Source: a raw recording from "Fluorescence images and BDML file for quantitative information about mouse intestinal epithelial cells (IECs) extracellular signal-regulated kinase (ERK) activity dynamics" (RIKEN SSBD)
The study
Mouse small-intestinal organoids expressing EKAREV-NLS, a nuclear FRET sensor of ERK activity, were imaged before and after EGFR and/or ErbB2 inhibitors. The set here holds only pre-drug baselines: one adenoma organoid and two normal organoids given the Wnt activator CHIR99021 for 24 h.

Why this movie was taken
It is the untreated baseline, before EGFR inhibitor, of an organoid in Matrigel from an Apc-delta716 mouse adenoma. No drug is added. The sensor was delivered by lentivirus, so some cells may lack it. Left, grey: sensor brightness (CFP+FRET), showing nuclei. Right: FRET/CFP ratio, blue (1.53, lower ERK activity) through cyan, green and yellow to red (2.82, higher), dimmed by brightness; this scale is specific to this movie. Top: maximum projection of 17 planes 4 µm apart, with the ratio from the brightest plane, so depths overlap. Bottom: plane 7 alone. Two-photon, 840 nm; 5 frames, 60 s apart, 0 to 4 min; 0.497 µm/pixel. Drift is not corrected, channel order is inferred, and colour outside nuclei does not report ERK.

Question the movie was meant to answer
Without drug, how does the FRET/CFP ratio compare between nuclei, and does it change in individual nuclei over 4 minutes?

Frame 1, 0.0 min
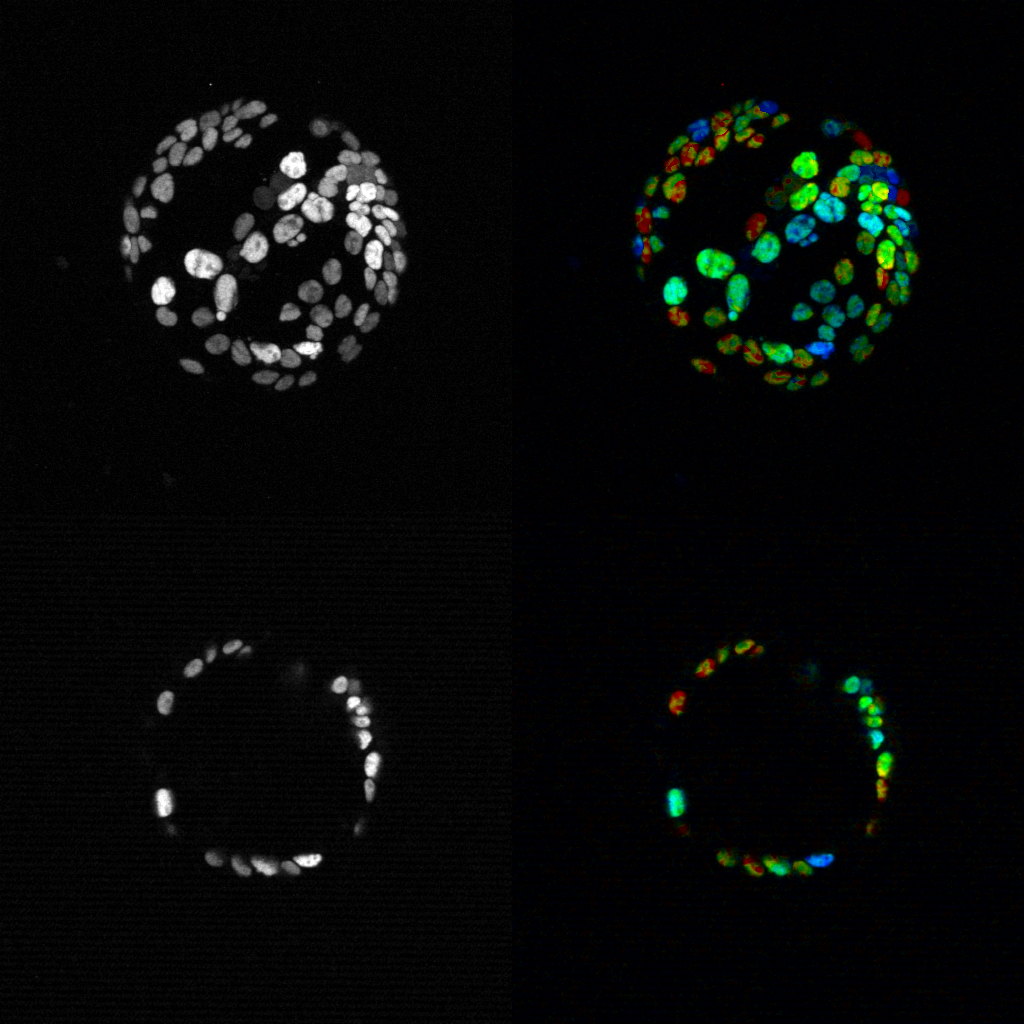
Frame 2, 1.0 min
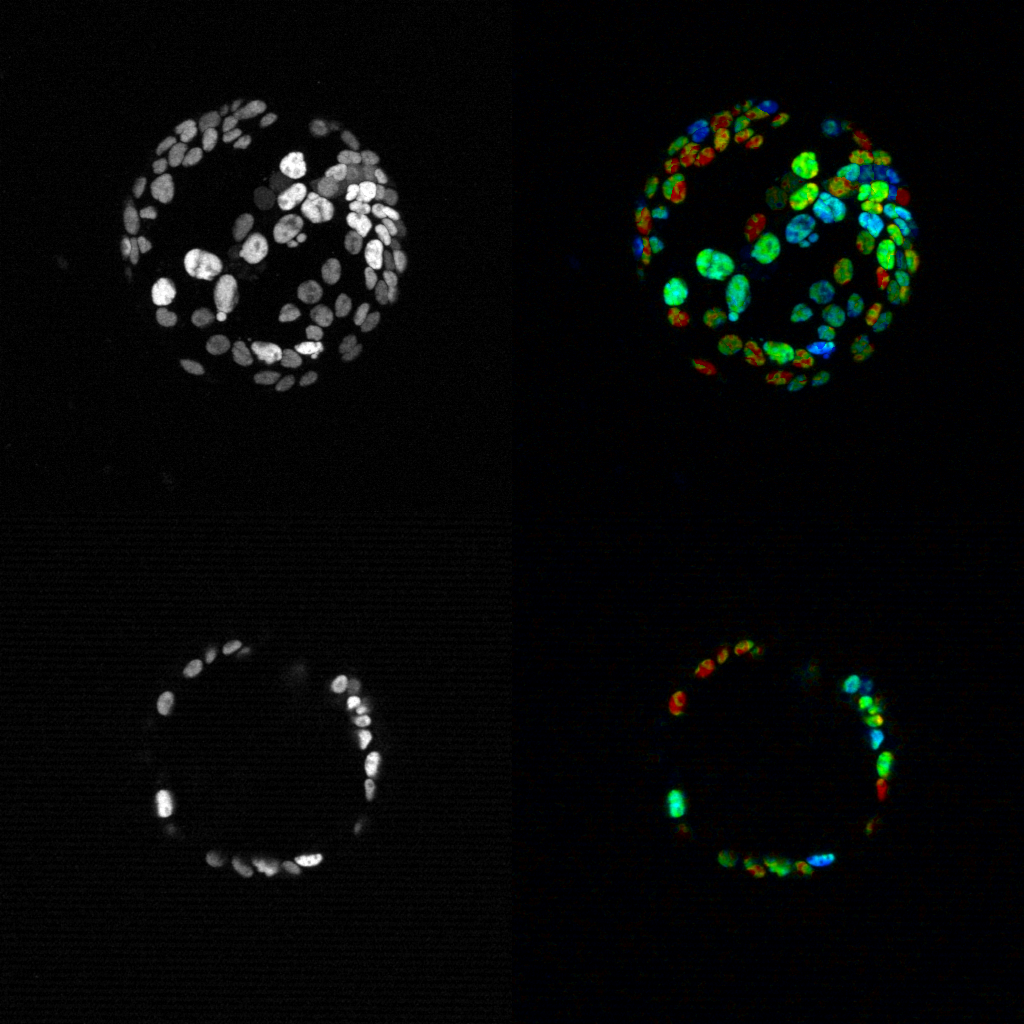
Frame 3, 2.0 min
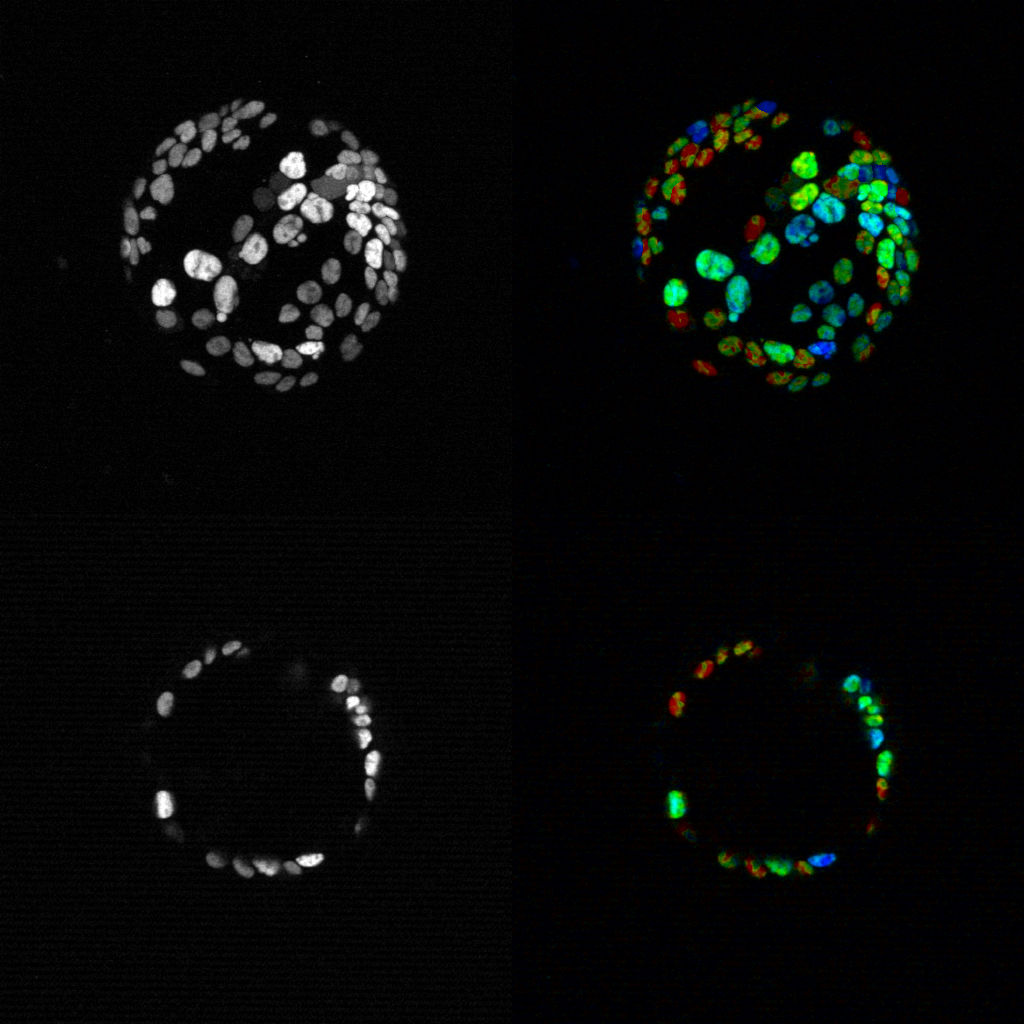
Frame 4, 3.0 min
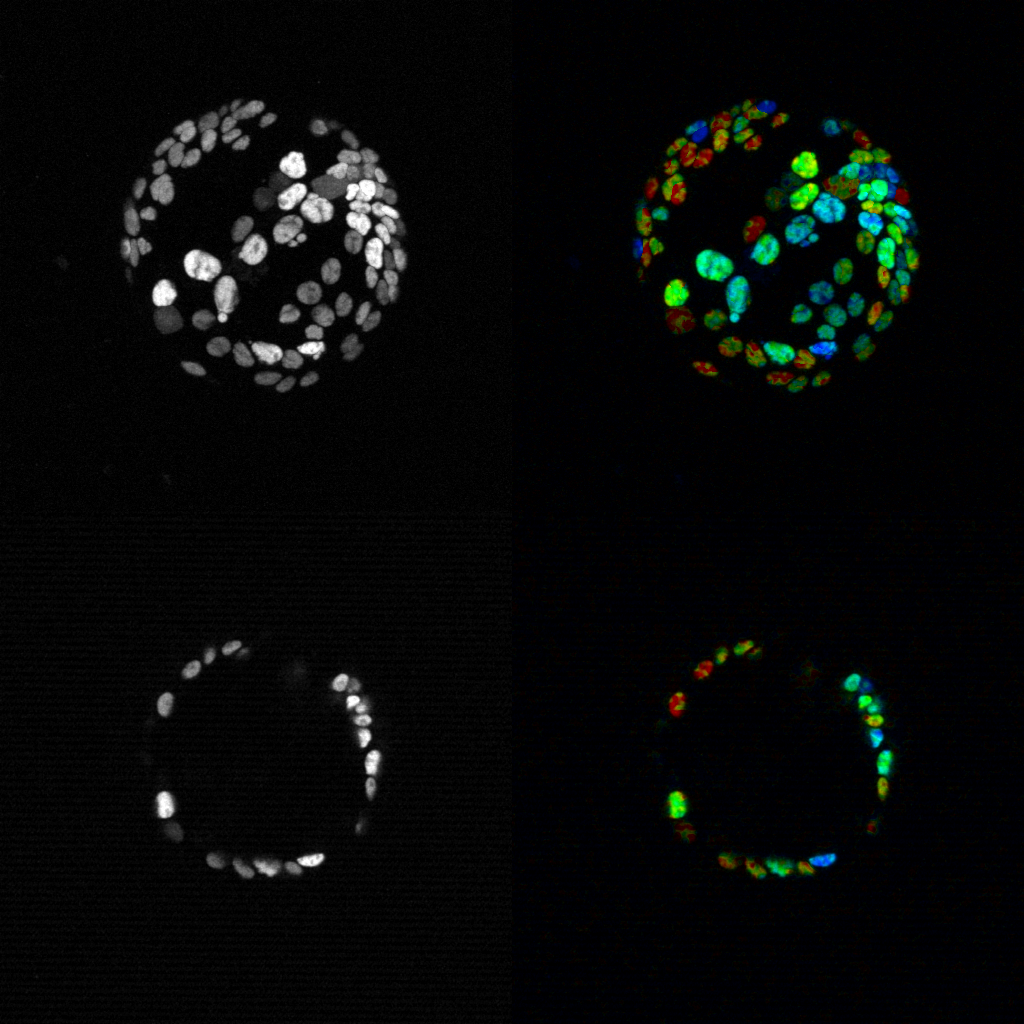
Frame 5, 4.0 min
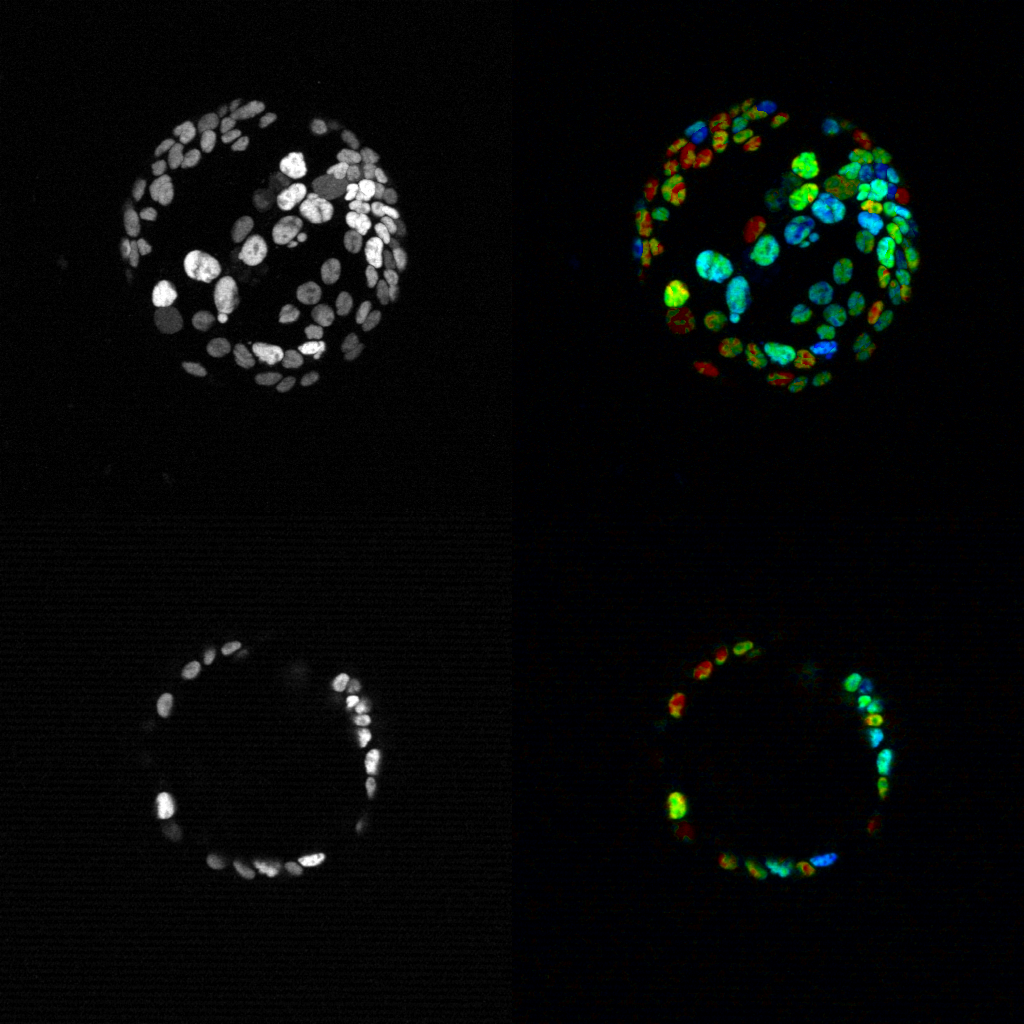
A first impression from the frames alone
ERK ratio climbs in a cell whose neighbour is entering mitosis. The left-wall nucleus rises from about 2.0 at the start to about 2.35 at 4.0 min, while typical minute steps are about 0.05. Its steepest rise follows the halo (2.0 min) and loss of nuclear outline (3.0 min) in the adjoining cell. Its size and brightness in plane 7 barely change. ERK activation in neighbours is known around dying cells in other epithelia (PMC9499537). A similar response to mitotic rounding, through membrane tension or shed EGFR ligand, is a guess from one pair. The nucleus had begun to rise slightly before envelope opening, so an independent pulse remains possible.

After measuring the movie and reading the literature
One ERK rise beside a dividing cell
One cell in a mouse gut-tumour organoid really raised its ERK sensor signal while the cell next to it entered division, but cells near a second division did not respond in the same way, so this is more likely one of the spontaneous ERK pulses already reported in these organoids.

The causal claim could not be properly tested. It needs many cell divisions, and this movie offers two envelope breakdowns in one organoid over four minutes. A clear rise is seen beside one of the two.

The observation itself holds. One bright nucleus on the left wall goes from a ratio of about 1.95 to 2.32, almost all in the last two minutes. Eleven other bright nuclei rose by at most 0.06. Plane 7 alone shows the same rise, so the projection did not create it; size and brightness stay steady and the whole nucleus changes. Light from the dim cell below is too weak to account for it (with my estimate). Detector saturation cannot be checked. The small rise before 2 min is within noise.

The cell below does lose its nuclear envelope: a halo at 2 min, a uniform rounded cell at 3 min. The timing matches the steepest step next door.

A second cell, at upper right, loses its outline between 0 and 2 min. None of eight hand-picked nearby nuclei rose by more than about 0.1, and only three of them lie as close as the target does to its mitotic cell. A later, wider set included one disc nearby that rose 0.19. Across 68 tracked discs, those near four mitotic-looking cells rose no more than the rest (one-sided p 0.23 to 0.68). Five of 68 discs rose by more than 0.3, the target among them, though the others are dimmer and less certain. These negatives are weak: distances are projected, contacts are unseen, and about half the adenoma cells lack the sensor. The other visible nucleus near the first mitosis changed by +0.05 to +0.17 depending on method, without a steady trend.

The likely source paper, PMC5988836, found by search, reports spontaneous, stochastic ERK pulses in single organoid cells and counts pulses in Apc-delta716 adenoma organoids, where they depend on EGFR. It also reports ligand-dependent propagation between cells, though not in normal organoids in EGF-containing medium. The passages read say nothing of mitotic neighbours. In skin, ERK bursts correlate with division (PMC4337632); in colon and breast epithelium the reported triggers are dying cells (PMC9499537; PMC11308913).

The simplest reading is an ordinary pulse caught on its way up beside a dividing cell. That it was spontaneous is inferred: neither peak nor fall was recorded. A mitosis-triggered response stays possible, at roughly one in ten. Hours of recording with visible cell borders would decide.

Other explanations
1. Mitotic rounding or shed EGFR ligand activates the neighbour (about 14%). For: apparent contact, timing, and ligand-dependent propagation between organoid cells is reported. Against: seen at 1 of 2 breakdowns; no group effect in the permutation test; the steep step falls in the same minute as completed breakdown, leaving little time for ligand, receptor, ERK and sensor lag (inference). Not excluded for an occasional response or one to earlier rounding.
2. A pulse propagated from an active neighbour, unrelated to mitosis (about 10%). For: the cell below already reads about 2.65, and propagation is reported. Against: propagation was not seen in normal organoids in EGF-rich ENR medium; the medium of this movie is not stated. No earlier pulse is seen.
3. The target itself nears mitosis and a mitotic kinase acts on the sensor (about 4%). Against: size and brightness steady; two searches found no supporting paper. Not directly testable.
4. Bleed-through, focus, drift or display artefact (about 4%). Against: plane 7 and projection agree, all quarters rise, area and brightness steady, other bright nuclei flat or falling.

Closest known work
Nearest: PMC5988836 (opened, parts). Same: EKAREV-NLS, single-cell ERK pulses in organoids, including Apc-delta716 adenoma. Different: 90-min recordings with 6-min smoothing; no link to a neighbour's mitosis in what I read. Left as new: only the coincidence of one rise with one adjacent mitosis.
PMC4337632 (opened, parts): mouse skin; frequency of radial ERK bursts correlates with cell division and is proposed to aid G2/M progression. A mitotic cell triggering its neighbours is not shown in the passages read.
PMC9499537 (opened, parts): human colon monolayers; waves triggered by apoptotic cells, not mitosis.
PMC11308913 (opened, parts): MCF10A; apoptosis-triggered ERK waves through MMP and EGFR.
PMC10530101 (abstract only, not opened): stretch and Piezo1 feed EGFR-ERK; makes a mechanical route conceivable.
PMC9167624 (opened, passages): Drosophila ERK reporter; nothing on mitotic neighbours found.

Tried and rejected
Spilled sensor from the mitotic cell: its light is about 0.11 against 0.91 for the target; by my estimate full overlap would shift the ratio about 0.07, and there is no gradient toward it. Projection as the cause: rejected for the target because plane 7 alone shows the same rise; not rejected for the neighbour distances. Averaging: disc, whole-nucleus and quarter means agree. Short excerpt: five frames cannot show a pulse peak or earlier trend. Global colour drift: other bright nuclei flat or falling. The threshold-60 projection segmentation merged target and mitotic cell and gave a false trace; discarded. FRET and CFP rebuilt from the display are not independent evidence. In the projection CFP did not fall consistently (0.224 to 0.225 while FRET rose); in plane 7 it fell by 9%. Apparent rise at (139,186) is partly colour-clipped and given no weight.

